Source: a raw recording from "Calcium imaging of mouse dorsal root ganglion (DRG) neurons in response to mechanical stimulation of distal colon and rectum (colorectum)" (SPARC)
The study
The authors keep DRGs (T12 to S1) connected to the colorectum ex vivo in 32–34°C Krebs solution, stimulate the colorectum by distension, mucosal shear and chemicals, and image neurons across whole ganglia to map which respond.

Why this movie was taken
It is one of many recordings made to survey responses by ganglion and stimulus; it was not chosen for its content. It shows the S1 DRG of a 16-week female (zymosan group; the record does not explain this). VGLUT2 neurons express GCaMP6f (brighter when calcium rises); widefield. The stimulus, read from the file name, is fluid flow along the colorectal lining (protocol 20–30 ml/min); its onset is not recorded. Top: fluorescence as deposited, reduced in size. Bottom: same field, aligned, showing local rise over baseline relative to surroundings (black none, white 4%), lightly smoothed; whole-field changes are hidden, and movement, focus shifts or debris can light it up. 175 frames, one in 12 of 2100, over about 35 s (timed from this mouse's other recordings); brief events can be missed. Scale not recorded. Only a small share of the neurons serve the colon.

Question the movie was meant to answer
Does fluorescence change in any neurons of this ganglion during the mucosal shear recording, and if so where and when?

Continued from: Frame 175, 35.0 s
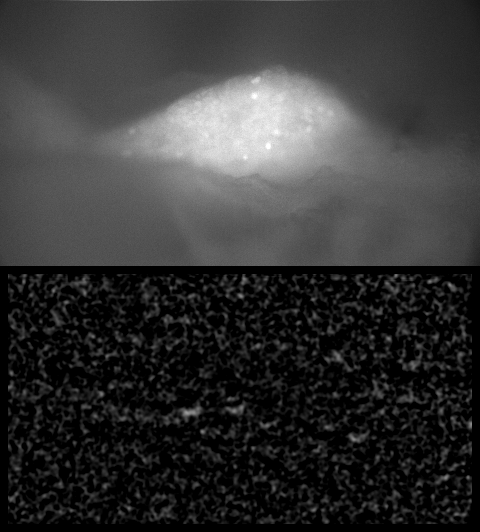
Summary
The S1 ganglion houses sensory somata whose spikes, arriving from peripheral endings, can open calcium channels and brighten GCaMP6f. Colonic afferents are a minority, so shear should recruit only scattered cells. Through 35 s the ganglion stayed mostly quiet, and its brightest somata kept a steady glow.

Movement dominated, and it probably records the stimulus. The tissue sat still until about 5 s, was displaced from 5.2 to 27.2 s, rocked back and forth from about 7.2 s until the end of that period, then returned and stayed still. The rocking's apparent spacing was about 0.6 s at 22–27 s, too close to the sampling limit to trust. In this ganglion's distension recordings the tissue shifts in four blocks of about 5 s, like the published pressure steps (PMC6513768), and its other shear recording shifts over nearly the same period as here. Flow therefore probably ran from about 5.2 to 27.3 s, though no onset was recorded.

The arcs are opposite rims of round specks in the optics, present at the same sites in a distension recording. They give no evidence of firing.

Two soma-sized changes remain. In the half away from the tapering end, a patch brightened 0.5–1% at 5.8–6.6 s while its neighbour nearer the upper margin dimmed. After release the neighbour brightened instead, at 27.2–27.4 s and, to about 1%, at 28.0–28.8 s.

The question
The movie answers this partly. No neuron shows a clear, sustained calcium rise during the probable flow. A 3% rise, the group's response criterion, lasting a few tenths of a second would have stood out in the sampled frames; rises near 1% mostly would not. The best candidate lies deep to the upper margin, in the half away from the tapering end: a patch at 27.2–27.4 s, nearly gone by 27.8 s, then stronger from 28.0 s, peaking at 28.2–28.6 s and gone by 29.2 s. It follows the probable end of flow, and the second rise came with the tissue at rest. The same spot brightens after most distension releases and after the other shear recording's flow. However, the bright and dim neighbours swap when loading begins, which suggests local tissue shift, so firing is possible but not established. The arcs at 0.0, 6.6, 22.3, 25.9 and 35.0 s should not be counted as responses.

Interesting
1. The displacement looks like an accidental stimulus record. Its match to loading in three other recordings of this ganglion makes confidence fairly high that loading causes it; whether through the nerve or the bath is unknown. Synchronised pump logging, and flow with the nerve slackened or cut, would test it.

2. The candidate spot brightens on release, after both flow and distension. If real, this could be an off-response, firing driven by rebound contraction, since muscular afferents respond to contraction (PMC6288476), or spikes caused by tugging the ganglion. Weaker brightenings also occur there before loading in two other recordings. Against it, the neighbour dims and the pattern reverses at onset. Confidence in the brightening is good, in its neuronal cause low. All 2100 frames, corrected for local motion and depth, should show fast rise and slower decay; a calcium-insensitive reference fluorophore, and flow repeated with the peripheral nerve blocked by lidocaine, would separate calcium from movement.

3. A few somata stayed much brighter than their neighbours without fluctuating. They may express more GCaMP6f, hold high resting calcium, or be damaged; the brightest approach the top of the display range, which could hide a rise. The cause is unknown. A reference fluorophore, a viability dye and a final potassium depolarisation would distinguish these.

